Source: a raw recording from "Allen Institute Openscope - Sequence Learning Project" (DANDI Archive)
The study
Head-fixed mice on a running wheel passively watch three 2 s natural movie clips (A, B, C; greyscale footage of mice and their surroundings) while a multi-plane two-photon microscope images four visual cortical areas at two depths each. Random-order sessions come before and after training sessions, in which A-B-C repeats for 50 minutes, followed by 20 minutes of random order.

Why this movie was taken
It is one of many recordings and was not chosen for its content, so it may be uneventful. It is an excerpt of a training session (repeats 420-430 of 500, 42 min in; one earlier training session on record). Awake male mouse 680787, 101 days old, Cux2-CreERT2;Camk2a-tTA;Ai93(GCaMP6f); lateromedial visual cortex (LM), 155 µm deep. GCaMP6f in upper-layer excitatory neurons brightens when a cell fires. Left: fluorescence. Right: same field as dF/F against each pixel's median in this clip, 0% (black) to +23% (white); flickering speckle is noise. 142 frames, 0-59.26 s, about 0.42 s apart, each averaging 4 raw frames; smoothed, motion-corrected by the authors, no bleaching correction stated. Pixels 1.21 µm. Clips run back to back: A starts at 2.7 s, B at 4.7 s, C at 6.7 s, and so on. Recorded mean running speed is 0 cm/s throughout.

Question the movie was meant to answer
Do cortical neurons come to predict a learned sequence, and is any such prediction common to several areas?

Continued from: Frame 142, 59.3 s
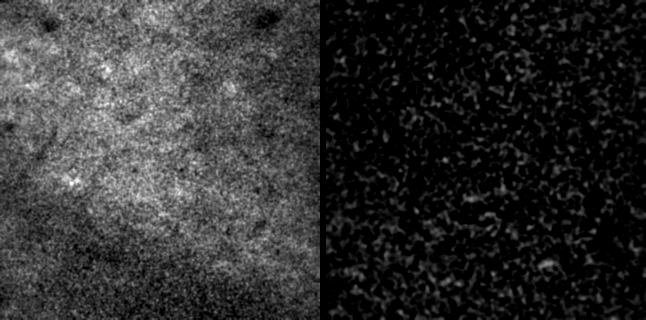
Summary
Layer 2/3 neurons in LM combine visual drive with recurrent and top-down input. Spiking admits calcium, which GCaMP6f reports as a delayed, fading signal. In this stationary mouse, firing was sparse, passed from cell to cell, and was paced by the clips. An upper-centre cell fired at eight of ten C-to-A changes (such as 26.5, 38.7 and 56.7 s), a central cell just after A began (26.9, 39.1, 45.0 s), a group below the centre 0.8 s into A (33.6, 57.6 s), a lower-left cell late in six A clips (34.5, 40.3, 58.4 s), others late in B (30.3, 54.6 s), and a right-edge cell in five C clips (37.4, 55.5 s). Of 58 brightening spots, 26 kept their place in the loop better than shuffled cycles (about 3 expected by chance). Cells often skipped cycles. Many transients lasted one or two frames, as GCaMP6f allows; fixed structures kept their pattern, so depth shifts explain little. There was no clear trend over the ten cycles.

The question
The movie does not show prediction. Several cells fired before a clip began, but in a fixed order, drive from the clip still playing predicts the same. A recording of this field nine days later, with clips and grey in random order, helps. The probable same lower-left cell fired late in all eight A clips, whether A, B, C or grey followed; the right-edge cell fired in six of seven C clips after any predecessor; the upper-centre cell fired at the end of three of seven C clips, each followed by B or grey. Clip content is therefore enough to explain this timing. That session followed training, so a learned component is not excluded; activity rising before a sequence can also exist before training (PMC10849505). Testing prediction needs matched cells before and after training, and other areas to show whether it is shared.

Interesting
1. The upper-centre cell became active before A. It may respond to the last frames of C. Fairly likely, since it also fired when C led to grey or B. Test: shorten or reverse the end of C.

2. Field-wide fluorescence rose and fell within about a second, on average slightly higher around A's onset, but also in B and C. The changes were larger where tissue is brighter, which fits neuropil input or a change in laser or detector gain better than stray screen light. The change is fairly certain, its cause is not. Test: compare with pupil size and laser power.

3. At the two C-to-A changes where the upper-centre cell was silent (14.7 and 44.8 s), another central cell fired. They might alternate, through inhibition or differing gaze. Low confidence: two cases. Test: compare both cells over all 500 repeats with eye position.

